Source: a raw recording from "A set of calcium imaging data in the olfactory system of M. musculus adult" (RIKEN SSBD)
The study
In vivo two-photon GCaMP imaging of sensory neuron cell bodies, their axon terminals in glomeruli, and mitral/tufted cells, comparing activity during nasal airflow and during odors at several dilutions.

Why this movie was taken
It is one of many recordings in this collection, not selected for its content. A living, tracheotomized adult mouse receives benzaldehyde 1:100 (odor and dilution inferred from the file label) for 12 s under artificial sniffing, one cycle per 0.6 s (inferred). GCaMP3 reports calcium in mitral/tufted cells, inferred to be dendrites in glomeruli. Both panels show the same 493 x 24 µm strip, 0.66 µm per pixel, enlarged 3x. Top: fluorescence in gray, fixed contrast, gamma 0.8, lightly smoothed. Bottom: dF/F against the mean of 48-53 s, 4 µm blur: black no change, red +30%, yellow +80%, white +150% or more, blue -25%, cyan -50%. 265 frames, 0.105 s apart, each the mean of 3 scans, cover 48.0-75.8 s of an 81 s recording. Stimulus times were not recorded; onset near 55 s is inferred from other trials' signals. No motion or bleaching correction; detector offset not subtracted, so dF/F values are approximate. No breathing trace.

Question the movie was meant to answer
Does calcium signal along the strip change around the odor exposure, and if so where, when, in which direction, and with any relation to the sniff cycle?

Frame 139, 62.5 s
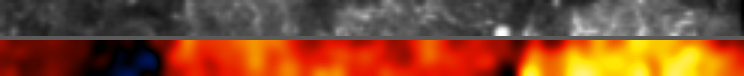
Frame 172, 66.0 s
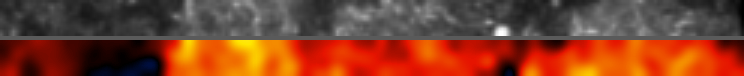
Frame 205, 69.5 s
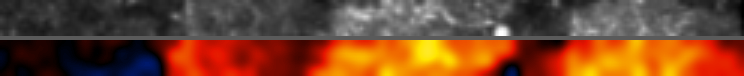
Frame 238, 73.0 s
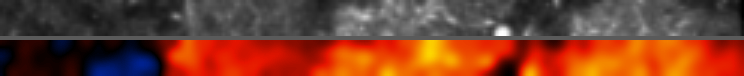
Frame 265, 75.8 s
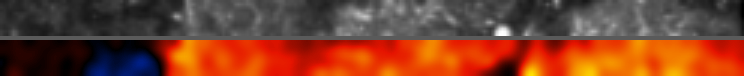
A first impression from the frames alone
The most sniff-locked tufts turn into a tonic, nearly rhythmless off-response after odor. Seen: the central tufts beat clearly with the sniff before odor and respond weakly during it (+20 to +35%). They climb to about +58% as odor drive ends, almost without rhythm, and are still near +40% at the end. Saturation is an unlikely reason for the lost rhythm, because the broad territory beats visibly at equal or higher dF/F. Known: off-responses occur in bulb glomeruli but are uncommon. Inference: release from inhibition, or a persistent depolarized state of the tufts or of external tufted cells, may replace airflow gating. Alternatively, the airflow input itself is weakened after odor. The earlier notes report the same event in three other trials of this strip.

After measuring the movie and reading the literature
One odor-bulb patch brightens, losing sniff rhythm, afterwards
In four of four repeat recordings from one mouse, a patch of nerve-cell branches in the smell-processing region that normally flickers with every artificial sniff brightened for several seconds after an odor appeared to end and flickered far less, while a neighboring patch kept flickering.

What cannot be tested comes first: there are no blank trials, stimulus times, sensory-terminal recordings or drugs, so the cause of this event is inference.

The olfactory bulb follows airflow even without odor. Before odor, the central patch of mitral/tufted dendrites beats once per 0.60 s with the largest amplitude of the territories compared, in 4/4 trials. During benzaldehyde it is modestly excited and keeps beating with a shifted phase, declining somewhat toward the end. When odor appears to stop, near 67.3 s, the centre climbs over 1-2 s while neighbours fall or dip. In the main movie it reaches about twice its starting fluorescence and is still well above baseline at 75.8 s.

Its rhythm then drops to 8-21% of pre-odor amplitude in 4/4 trials, or up to about 42% in the least favourable short window. This was measured in raw fluorescence, and an injected rhythm is recovered. The broad territory in the same frames beats 2.9-4.7 times more strongly than before odor in 4/4, so airflow has not stopped. Saturation is unlikely: in the two trials where brightness can be matched, the beat is 17.3 and 22.1 during odor but 2.8 and 6.4 afterwards at equal or lower brightness. In the other two, brightness never falls far enough for the comparison. Frame averaging and display scaling cannot easily remove one territory's beat and spare another's.

Evidence against a simple reading: the centre was not suppressed below baseline during odor. The mid territory also loses rhythm to varying degree (0.35-1.05 of pre-odor). The broad territory's beat phase jumps by 100-130 degrees at offset and drifts back, and central images shift by up to 0.7 display pixel. All four trials share one strip, mouse, odor and dilution.

My preferred account, about 60%, is an OFF response: end of odor releases suppression or adaptation, and a tonic excited state masks or replaces airflow gating. Lingering odor at falling concentration is the main rival, about 28%; it would explain the other territories' behaviour but should itself be sniff-gated.

Persistent OFF responses in mouse mitral/tufted glomerular dendrites are already published (PMC13066794), and juxtaglomerular OFF cells are known (PMC3578271). What may remain new is only the loss of sniff rhythm in an OFF-responding territory. I found no report of it, but the likely source paper was unavailable. I score it as a repeatable new case of a known kind.

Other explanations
1. Residual odor or slow washout, the glomerulus responding more at an intermediate concentration (about 28%). For: broad territory beats 2.9-4.7 times its pre-odor size after odor (4/4), its phase moves by about 100-130 degrees toward later in the cycle at offset and drifts back (4/4), and mid rises from about 69 to 76 s. Against: lingering odor should still be sniff-gated, as in the broad territory. Not excluded; may coexist with the leading account.

2. Indicator or cell saturation hiding the beat (about 4%). Matched-brightness test: other3 beats at 17.3 at +0.56 during odor but 2.8 at only +0.36 after; other4 22.1 at +0.71 versus 6.4 at +0.74. In main and other2 the after-odor signal never falls to the odor level (+0.79 vs +0.54; +0.68 vs +0.48), so the match exists in 2/4 only. Other3 also drifts downward across the strip, which weakens its match.

3. Focus or tissue shift (about 5%). For: central image correlation with pre-odor is 0.85-0.90 and shift up to 0.7 display px; the mid territory changes more (r 0.56-0.78, up to 1.8 px in main and other2). Against: sharp timing, 4/4 repeats, opposite signs in neighbours. Axial focus has no independent channel.

4. Airflow weakened as sole cause (about 3%). Against: broad territory beats, 4/4.

5. Frequency doubling, phase cancellation, repeated frames: tested and not supported.

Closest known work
Nearest: PMC13066794 (opened by passages). Same: mouse mitral/tufted glomerular dendrites, two-photon GCaMP6f, OFF responses lasting seconds, largely in other glomeruli than those driven during odor; rebound excitation mentioned; release of odor-evoked inhibition proposed. Differs: population geometry of OFF patterns; in the passages read nothing on loss of sniff rhythm. Left as possibly new: only that one OFF-responding territory loses most of its airflow rhythm.

PMC3578271 (opened by passages): juxtaglomerular neurons with OFF calcium responses that follow offset as odor duration changes. Differs: cell bodies, transient, no sniff-band analysis in passages read.

PMC6397952 (opened by passages): mitral/tufted cells responding to concentration decrements. Differs: spikes per sniff after 2-fold steps.

PMC8059884 (opened by passages): inhalation-linked glutamate and calcium in mitral/tufted dendrites; some signals return slowly after offset, and calcium suppression is nearly always mirrored in glutamate input. Differs: no beat-losing OFF rise in passages read.

PMC7378796 (opened by passages): sniff-locking of sensory and projection neurons; nothing found on the post-odor state.

PMC5719977: opened, no match for offset terms. PMC4672005 and PMC7335155: seen in search only.

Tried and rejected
Processing: 3-scan averaging (0.105 s) is short against the 0.6 s cycle and the same frames show the broad beat; a beat injected into the decoded trace is recovered, though this does not test the earlier averaging. A move to double frequency is not supported: post-odor 3.33 Hz power is 0.4-2.0, near noise in 3/4, about twice noise in other2. Local phase cancellation: block amplitude falls too (main, other2, other4 only). Pixel saturation and repeated frames: none in the central ROI. dF/F scaling: raw fluorescence used. Strip-wide brightening: neighbours fall or dip as the centre rises. Excerpting: the movie ends at 75.8 of 81 s, so recovery is not seen and cannot be judged. The bright spot was unusable as a marker (6-8% of its pixels saturated).

